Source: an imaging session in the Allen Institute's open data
# Eye movements change which cells answer a familiar picture

This mouse had seen the same eight photographs in 26 earlier sessions. After so much practice, one might expect each picture to own a settled group of neurons in her primary visual cortex. Instead, many of the most responsive cells answered their picture mainly while the eye pointed within a narrow window, often about five degrees wide. One small eye movement silenced some of them and woke others, with nothing changed on the screen. On average, eye movements stirred this population more than the picture changes she had been trained to report.

The cells were just as particular about time. About half of those with reliable timing fired after their picture had vanished, and these cells kept their strength with repetition while the others weakened.

## The circuit and the experiment

Primary visual cortex (V1) receives signals from the retina by way of the thalamus. Excitatory neurons in its layer 2/3 combine input from layer 4 with local excitation, inhibition and feedback, and send the result to higher visual areas. Each cell looks at a patch of the visual field, its receptive field, which moves with the eye.

This Allen Institute session followed 534 such neurons, in one plane 175 µm deep, in a 140-day-old female mouse. The cells made the slow calcium indicator GCaMP6s and were imaged 31 times a second. An "event" below is a detected calcium rise, which probably reflects a burst of spikes more often than a single one. Single-cell response sizes and timings come from fluorescence with the indicator's slow decay removed. The glow of the surrounding axons and dendrites, the neuropil, was subtracted.

The mouse had learned to lick for water when a repeating picture changed. On this day the spout was withdrawn and she only watched, head fixed, on a running disc. For an hour, pictures appeared for 250 ms with 500 ms of grey between them. The picture changed 357 times, typically after a dozen flashes, and 200 flashes were omitted. Five minutes of grey came before and after, and ten showings of a 30-second film ended the session.

The basic response was sparse, as is usual in this layer. A third of the cells (181) clearly distinguished among the pictures, and every picture was the favourite of 11 to 32 of them. Fainter preferences would bring the share to about half. An average flash and its following gap held events from only about 2% of the cells. Fewer than 50 cells supplied half of the hour's summed event amplitude.

The mouse was restless. She ran during nearly half of the flashes and made at least 678 saccades, or rapid eye movements, with a typical size of 6°. Her gaze ranged over about 11° horizontally but only 2° vertically. These degrees rest on a standard eye geometry, and the true angles could be up to twice as large.

## 1. Many cells answer their picture only from certain eye positions

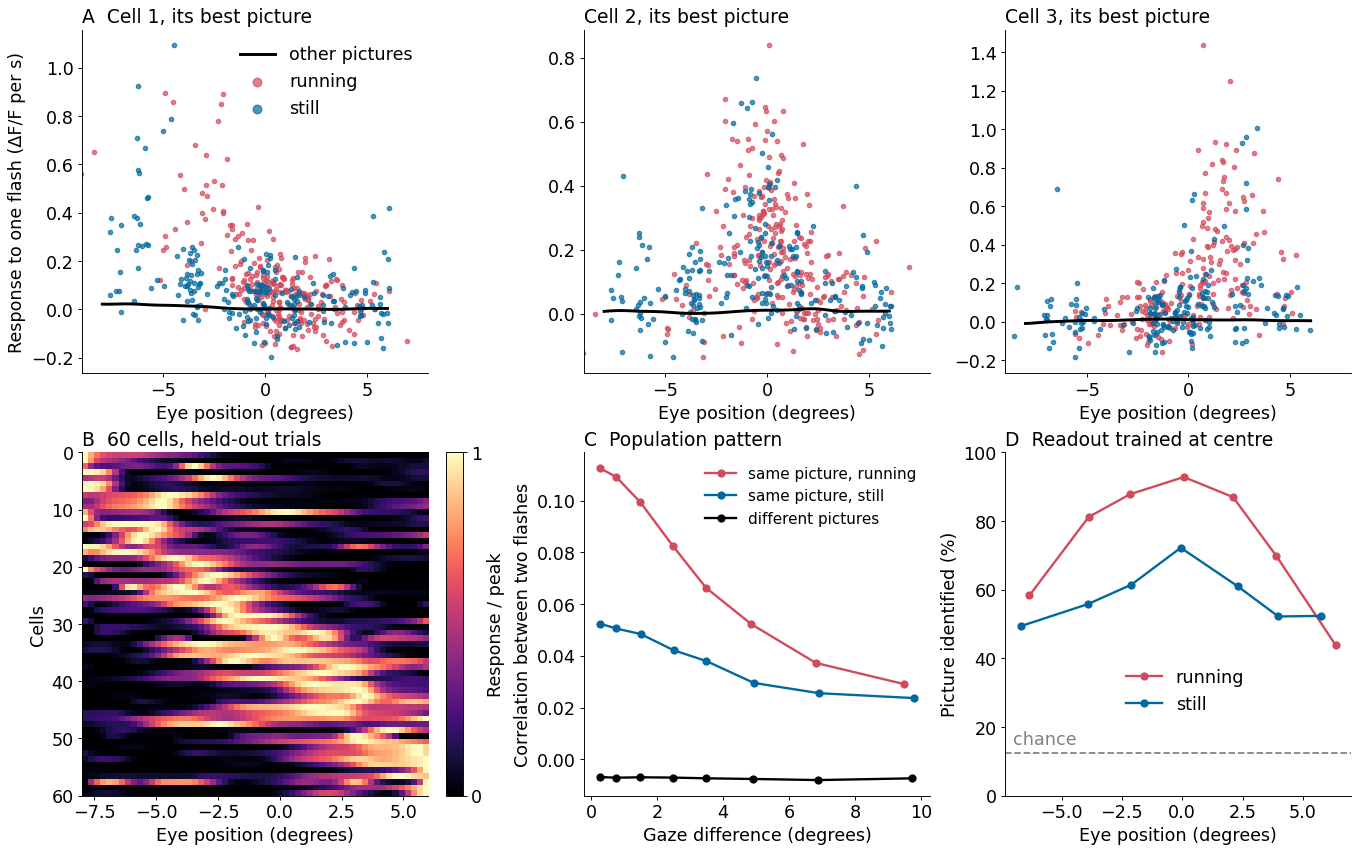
*A: three clearly gaze-dependent cells, one dot per flash. B: all 60 such cells, ordered on half of the trials and shown on the other half. C: similarity of the population's response to two flashes. D: how well the picture can be read from the cells as the eye leaves its usual position.*

Of the 181 picture-selective cells, 60 depended on horizontal eye position, over and above running, pupil size, repetition and time in the session. They included 30 of the 45 strongest responders. In those 45 cells, gaze predicted on average 13% of the flash-to-flash variance on held-out trials, at least twice as much as running or pupil size. In the most dependent cell it predicted 46%. In most weak responders it predicted nothing measurable.

Different cells preferred different eye positions, and together they covered the whole range. In the 30 cells whose window lay entirely inside that range, its median width at half height was about 5°, slightly less than one saccade. The other windows ran off the end of the range and could be wider.

Saccades provided a natural experiment. When one carried the eye into a cell's window while the picture kept repeating, the response jumped from 18% of the cell's usual peak to about 110% on the first full flash afterwards. It fell back to 65% on the next, partly because the eye was already drifting away. The response rose in 54 of the 60 cells. Saccades out of the window cut responses from about 85% to 17%.

Arousal is a poor explanation, because a cell's window had the same shape during running and rest (median correlation 0.85). Nor did eye position simply turn a cell up or down. Its gaze profile for its best picture was repeatable (0.82) but bore little resemblance to its profile for the other pictures (0.19). The neighbouring neuropil varied with gaze less than a fifth as much as the cell did.

The population inherited this dependence. A linear readout trained with the eye near its usual position identified the picture on 85% of held-out flashes there, but on only 50% when the eye was more than 5° away. Chance is 12.5%, so a part of the code did survive the shift. Much of the rest was rearranged rather than lost, since a readout trained at all eye positions scored 72% on those distant flashes.

The probable mechanism is plain optics. Moving the eye slides an edge or texture onto or off the subregions of a receptive field. A high firing threshold would then turn a modest change of input into the difference between bursting and silence. Receptive fields were not mapped here, so this remains an inference. Whatever weeks of training had done, they had not made these cells indifferent to where the eye pointed.

## 2. Gaze makes cells look like teams

Neurons that fluctuate together across repeats of a stimulus are often taken to be wired together. Here the average pair hardly did so: the correlation was 0.003 once the neuropil signal was removed, which probably takes some real shared activity with it. Gaze-dependent cells that liked the same picture were different. Pairs whose windows lay within 2° of each other had a correlation of 0.19. Pairs whose windows were 5° or more apart had a slight tendency to take turns, with a correlation of −0.04.

Accounting for eye position halved the first figure, to 0.09, and abolished the turn-taking. Accounting for running and pupil size barely mattered, leaving 0.17. A picture could therefore have several apparent teams of cells, and the eye helped choose which one played. The remaining correlation could reflect shared connections or imperfect eye tracking.

A preprint on marmoset V1 reports that tiny fixational eye movements explain nearly all shared variability there (bioRxiv 2026, PMC13738441). This session shows a coarser, partial version among the gaze-dependent cells of a mouse, despite its much blurrier vision.

Gaze did not explain all the instability. At matched eye position, responses to the same picture were less alike when more than half an hour apart (correlation 0.06) than when one to five minutes apart (0.09). Slow changes in the cells, the animal's state or the focal plane could each contribute.

## 3. Three sets of cells carry the picture through the gap

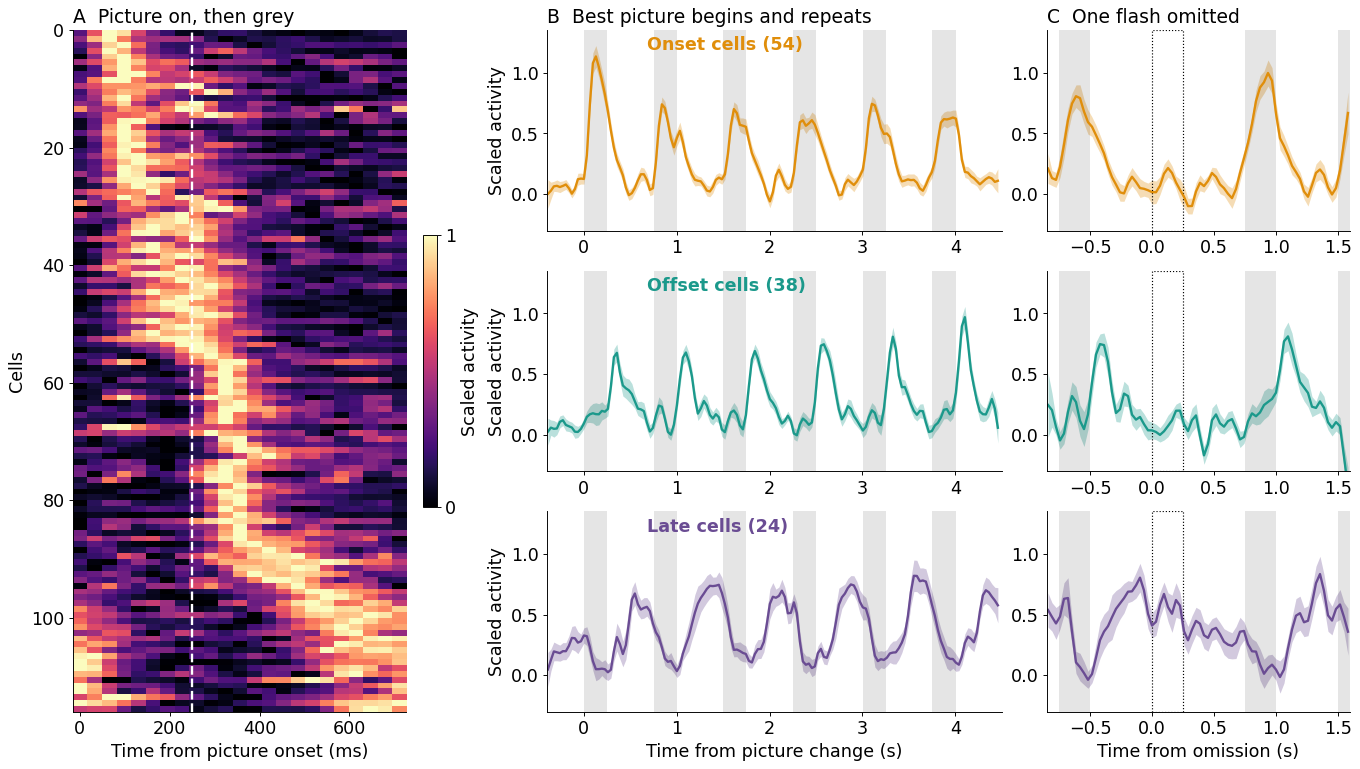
*A: each cell's response to its best picture, ordered on half of the trials and shown on the other half. The dashed line marks the picture's end. B and C: group averages with standard errors. Grey bars are flashes, and the dotted box is an omitted flash.*

Among the selective cells, 116 had a repeatable time course. Only 54 of these, the onset cells, peaked while the picture was on, at a median of 130 ms. Another 38, the offset cells, gave a sharp burst about 70 ms after it disappeared. The remaining 24, the late cells, built up during the grey gap, peaked about 610 ms after picture onset, and were cut off by the next flash. The offset burst formed a distinct cluster in time, whereas the late cells were spread out. The three kinds were intermingled in the tissue.

The delays were not an effect of the slow indicator. Fluorescence climbed during the picture in every onset cell, but in only about a tenth of the offset and late cells. These rose afterwards, and went on rising once the neuropil around them had begun to fall.

These cells reported which picture had just been shown. The population identified it on 61% of flashes from activity during the picture, 58% from the first part of the gap and 35% from the last part. But a readout trained during the picture scored only 27% just after it. The information passed to a largely different set of cells.

Offset cells probably respond to the return to grey as a stimulus in its own right, since every dark patch brightens and every bright patch dims. Late cells look more like neurons that are inhibited by the flash and then rebound slowly.

Omissions fit this simple reading and revealed little sign of surprise. Onset and offset cells stayed quiet when their picture failed to appear. Late cells, spared their usual interruption, kept firing and faded to about half their normal level by the end of the lengthened gap. Only 14 of all 534 cells were significantly more active during an omission than during the preceding flash, five of them late cells, and the population's event rate did not rise. Inhibitory VIP neurons are known to ramp upward through omissions of familiar pictures in this task (eLife 2020, PMC7043888). The late excitatory cells here, as a group, did the opposite.

## 4. Repetition weakens the start of the response but spares its end

When their picture first replaced another, onset cells responded about 35% more strongly than on its fourth to eighth flashes. The whole drop occurred by the second flash. It appeared in 37 of the 54 cells and survived allowance for gaze, running and saccades.

Offset and late cells did not weaken. The offset cells' average creeps upward in the figure above, but that rise vanished on flashes that had played no part in selecting the cells. Late cells were 10 to 25% weaker on the first flash than later, which is only a hint of strengthening because calcium lingering between flashes can mimic growth. The contrast with the onset cells held for assumed indicator decay times from 1 to 2.2 seconds.

A new picture thus shifted activity earlier in the flash cycle while adding little to the total. The population's event rate rose by about 6% at a change, which was within chance variation. The mouse nonetheless noticed. When running, she slowed by 7.3 cm/s in the second after a change, against 2.2 cm/s after an ordinary repeat, although no water was on offer.

Depression of recently used synapses is a likely cause of the weakening. Other work shows that layer 2/3 contains both depressing and sensitizing excitatory cells, depending on the balance of their input from two classes of inhibitory neuron (Nature Communications 2022, PMC8873261). This session suggests that how much a cell adapts is related to when it fires. One guess is that adaptation to a picture builds a cortical negative afterimage, which sustains the drive to offset and late cells each time the screen turns grey.

## 5. A saccade at rest is a bigger event than a picture change

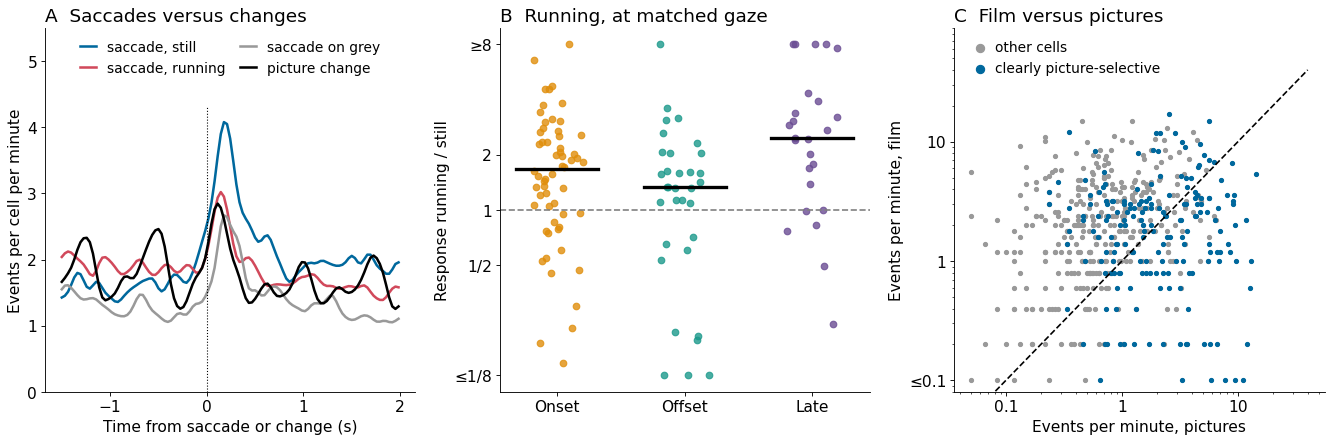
*A: event rate of all cells around picture changes, saccades among the flashes (still or running) and saccades on the grey screen. B: effect of running on each cell's response to its best picture, with medians as bars. C: each cell's event rate during pictures and film. Cells above the dashed line were more active during the film.*

In the three quarters of a second after a saccade, the population's event rate averaged 1.5 times its earlier level, compared with 1.06 times after a picture change. The burst peaked about 200 ms after the eye moved. Saccades significantly excited 135 cells, or a quarter. A survey of other Allen recordings found about 9% responsive to saccades, though with a stricter criterion (eNeuro 2023, PMC10506534).

Eye and body were tightly coupled in this mouse: about 80% of running bouts began within a second of a saccade, against a quarter expected by chance. Yet running did not cause the burst. The 104 saccades made while she stayed still raised the event rate 1.9-fold. The 140 made in mid-run, which were about half as large, raised it only 1.1-fold, much like a picture change. The burst kept most of its size (1.4-fold) for the 58 saccades during which the brain barely moved under the microscope.

Part of the burst is probably visual, since a saccade brings the picture to cells that have not adapted to it. But saccades on the plain grey screen still raised the rate up to 1.4-fold. Mouse V1 is known to receive a non-visual saccade signal from the pulvinar nucleus of the thalamus (Nature 2022, PMC9534749), which could supply this response. A brief surge of arousal, or the moving image of the screen's edge, could too.

## 6. Running redistributes activity and favours the late cells

Summed event amplitude was 1.2 times higher during running than at rest, a faint version of the well-known boost that locomotion gives V1. Just five cells accounted for 97% of the net increase, because gains and losses among the others nearly cancelled. With the eye near its central position, running raised activity in 88 cells and lowered it in 105. About 13 of each would be expected by chance.

The gains went mainly to cells that carried the picture. At matched gaze, the median onset cell responded 1.7 times more strongly during running, and the median late cell 2.5 times. Offset cells varied widely and showed no significant change (1.3 times). With gaze central, the picture could be identified on 93% of running flashes and 72% of resting ones.

Pupil-linked arousal did not reproduce this. In the resting mouse, a wide pupil brought no increase in any of the three groups. Running still boosted onset and late cells when both states had similarly wide pupils.

Locomotion is known to recruit several classes of inhibitory neuron during visual stimulation (eLife 2016, PMC5030095). Extra drive combined with extra inhibition would favour well-driven cells and suppress the rest, as seen here. Slowly building late responses may depend most on that sustained drive, though this is a guess.

## 7. The quiet majority wakes for the film

The familiar pictures raised overall activity only modestly. Cells averaged 1.7 events per minute during the flashes, compared with 1.3 on the grey screen before and 1.2 after. When the hour of flashes stopped, the population gave no clear response.

The film raised the rate to 2.8 events per minute. During its five minutes, 383 cells exceeded one event per minute, whereas only 173 to 276 did so in any of the twelve five-minute stretches of pictures. Events recurred at particular moments of the film in 302 cells, including 205 of the 353 that had shown no clear picture preference. Many cells that made little of the eight pictures could therefore be driven by other sights.

The film's advantage was twofold during running but only 1.2-fold at rest. Its first showing was the strongest, at 3.8 events per minute, and the other nine held between 2.3 and 3.2. Gaze mattered here too. Responses to the same scene were much more alike when eye positions agreed within 1° (correlation 0.13) than when they differed by over 6° (0.05).

Motion and a wider variety of features probably explain much of the film's strength. The pupil was also wider during the film, but a 1.5-fold advantage remained at matched pupil size. Familiarity may add to the gap, because familiar pictures are known to evoke less activity than novel ones in this task (eLife 2020, PMC7043888). With no novel still pictures in this session, content and familiarity cannot be separated.

## What this patch of cortex reports

In this one mouse, on one day, a strongly responsive layer 2/3 cell signalled a narrow combination: a particular picture, often from a particular eye position, at a particular moment after it appeared or vanished. Running adjusted how loudly it spoke. Part of what looked like unreliability in the strongest cells was probably a faithful report of a retinal image that kept shifting.

This leaves a problem for the rest of the brain. A surge of activity in these cells was better evidence that the eye had moved than that the picture had changed. To detect changes, downstream areas would need to use which cells fire and when, pool across cells with different gaze windows, or discount the moments after a saccade. Whether the circuit behaves the same way while the mouse is working for water is something this passive session cannot show.

